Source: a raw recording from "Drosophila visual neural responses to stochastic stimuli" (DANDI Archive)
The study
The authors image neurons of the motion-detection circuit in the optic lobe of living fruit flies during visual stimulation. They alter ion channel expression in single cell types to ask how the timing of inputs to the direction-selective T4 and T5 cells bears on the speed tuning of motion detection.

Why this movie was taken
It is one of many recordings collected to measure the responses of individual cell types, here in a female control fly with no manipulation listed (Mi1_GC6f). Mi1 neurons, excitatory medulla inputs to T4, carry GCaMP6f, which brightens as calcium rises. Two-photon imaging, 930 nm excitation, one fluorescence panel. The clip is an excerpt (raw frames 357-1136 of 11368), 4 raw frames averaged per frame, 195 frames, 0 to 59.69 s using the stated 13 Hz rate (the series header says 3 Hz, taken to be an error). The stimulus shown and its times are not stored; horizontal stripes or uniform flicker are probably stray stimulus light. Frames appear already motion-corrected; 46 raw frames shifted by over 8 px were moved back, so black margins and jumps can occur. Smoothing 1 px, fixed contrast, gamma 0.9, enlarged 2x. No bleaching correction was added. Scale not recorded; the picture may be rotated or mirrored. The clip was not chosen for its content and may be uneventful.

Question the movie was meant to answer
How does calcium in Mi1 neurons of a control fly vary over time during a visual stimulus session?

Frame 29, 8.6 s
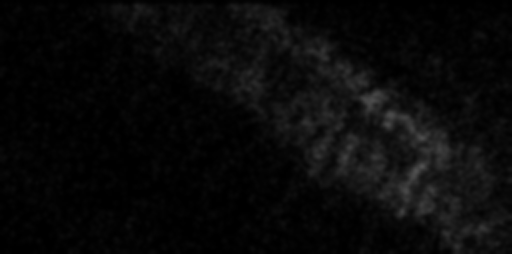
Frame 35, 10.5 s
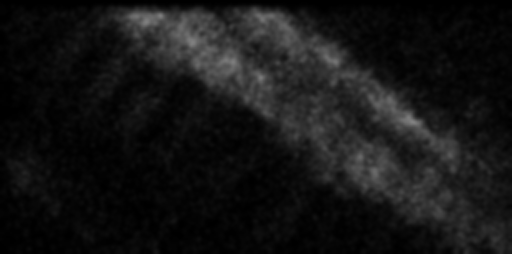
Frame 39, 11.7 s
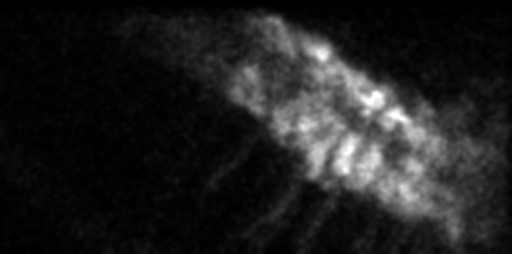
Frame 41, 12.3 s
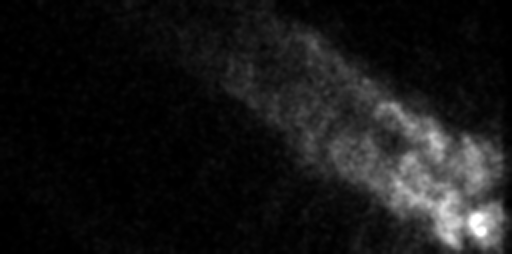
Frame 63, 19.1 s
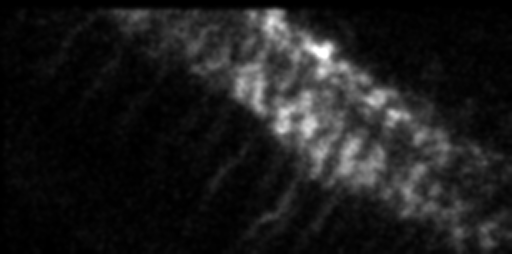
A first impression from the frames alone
Calcium falls to a trough after each response, then ramps up over seconds, mostly in the same columns. Frames: after a response the whole layer is near its floor (3.4, 22.2-23.7, 30.5, 42.5, 54.5 s). GCaMP6f then climbs over about 2-5 s, led by the mid-to-far columns, while the near end stays dim. The level just before a fast response (36.3, 47.7 s) is clearly above the trough that follows it (42.5, 54.5 s), so a response seems to push calcium below a tonic level. Knowledge: GCaMP6f kinetics are far faster than this ramp. Inference: the ramp could be recovery from inhibition or adaptation upstream of or within Mi1, return to a grey background, or a slow stimulus. A history-dependent baseline would change the drive T4 starts from.

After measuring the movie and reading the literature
Calcium drops to a fixed floor, then ramps
In one fly, all six big calcium waves in Mi1 visual neurons ended at the same low level, and in four of the six gaps calcium then crept up clearly over seconds in the same columns, but without a stimulus log we cannot say whether the light or the brain caused it.

The cause cannot be decided here: the stimulus log and a recording in constant light or darkness are both missing, and the layer-mean test for a level lower after a burst than before is not significant against circular shifts. The pattern itself is real.

Mi1 cells carry light-increment signals to T4. In this clip the visible Mi1 layer lights up about tenfold every 8 to 12 s, as a sweep along the columns. After 6 of 6 responses calcium falls to the same floor (115-124 units), although peaks range from 828 to 1191. The next rise starts 4.45 s (SD 0.50) after the response ends, while the time from there to the next response ranges from 1.1 to 5.5 s. The small spread of the delay survives eight threshold choices; its absolute length does not. The ramp is strong in 4 of 6 gaps, and its maps correlate between gaps at 0.39-0.85. Two ramps are weak, and an image shift of about 6 px could imitate gains of their size, but not the strong ones.

That a response pushes calcium below a tonic level is not shown. The floor varies 3% and ignores the preceding peak, so it may be plain unstimulated fluorescence. Ramp onset follows each column's own response end in some events and contradicts it in others, which argues against a simple timer inside each cell.

Light leads the explanations. In the slo-RNAi movie the stray light shows the screen brighten and go black, and Mi1 gives a burst and a flat floor. The reproducible sweep times also suggest moving patterns. Against light, two background regions stay level while the layer nearly doubles; a third, next to the layer, rises, and the recording's sensitivity to stray light is unknown. Burst intervals are irregular.

The pattern recurs in 1 of 5 other movies, GluCl-RNAi, with the level lower after than before in 5 of 5 bursts and matching ramp maps, but a less constant delay. Neither of the two other controls shows it.

Averaging four frames (0.3 s), smoothing and fixed contrast cannot make ramps of seconds; motion correction or focus could alter weak ones; the 60 s excerpt leaves only six events from one fly.

The nearest paper opened shows an Mi1 plateau in light and return to baseline at light off. A similar silence followed by a column-specific ramp was not found, but the source paper could not be read. Logged stimuli, or constant grey and darkness, would decide.

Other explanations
1. Self-generated slow waves with a silent period, about 25%. For: delay CV 0.09-0.11 at every threshold tried, ramp CV 0.53-0.75; smooth trace (0.128 against 0.22-0.39 in other movies); irregular intervals; the two waves that start at the far end (27.7, 38.8 s) grow out of the far-column ramp. Against: reproducible sweep speeds; absent in 2 of 2 other control flies; delay not constant in rec_15982209. Dark or constant-grey test not available.
2. Post-response suppression or adaptation in Mi1 or its inputs (first reader), about 20%. For: ramp onset follows the previous response; level before a burst exceeds the floor in 5 of 5. Against: floor ignores the preceding peak (r = -0.01); silent period against peak gives r = -0.80 (opposite to deeper suppression after larger responses) and against integral +0.37, n = 5. Column onset does not consistently track that column's own response end (r = 0.33, -0.60, -0.70, 0.65, 0.64, 0.01): events 4 and 5 fit a local clock, events 2 and 3 contradict it. A common floor may simply be unstimulated fluorescence. The trough is also present with GluCl RNAi in Mi1, which speaks against a need for that receptor if the knockdown worked.
3. Movement, focus or registration, about 5%. It can produce the size of the weak ramps (false gain up to 1.21) but not the strong ones (1.90-2.42). Focus was not tested directly.

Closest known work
Nearest opened: PMC13211874 (passages). Same: Mi1, GCaMP6f; light gives a transient then a plateau, and calcium returns to baseline at light off; C2 silencing raises the peak. What is left as new: a near-constant multi-second silence and a ramp in the same columns, neither described in the passages read.
PMC6079023 (passages opened): L1 activation hyperpolarises Mi1 and lowers its calcium below rest. Differs: optogenetic drive, not response history.
PMC8967382 (passages opened): L1 calcium has a sustained luminance-dependent part, a possible upstream route to a tonic Mi1 level. No such ramp in the passages read.
PMC7485980 (passages opened): slow periodic brain movement near 0.04 Hz in about half of its bath recordings; a caution, but slower than the 8-12 s rhythm here.
PMC10256145 (not opened; abstract listing): contrast normalization changes response time course in Drosophila visual interneurons.

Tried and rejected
Trough depth scaling with preceding peak: absent (r = -0.01). Silent period against peak r = -0.80 and integral r = 0.37: five events, inconsistent. Per-column timer: inconsistent across six events. Event-triggered change against circular shifts: not significant in the main clip, and only rec_15982209 reaches the edge (-0.38; 95% null -0.37 to 0.51). Shared stimulus script between rec_15982466 and rec_15982209: event times do not match. Threshold dependence of the delay: spread robust, absolute value not. Movement control: explains up to 1.21x mean gain. Searches for spontaneous waves, seizure-like waves and post-response suppression in fly visual neurons gave no direct match.

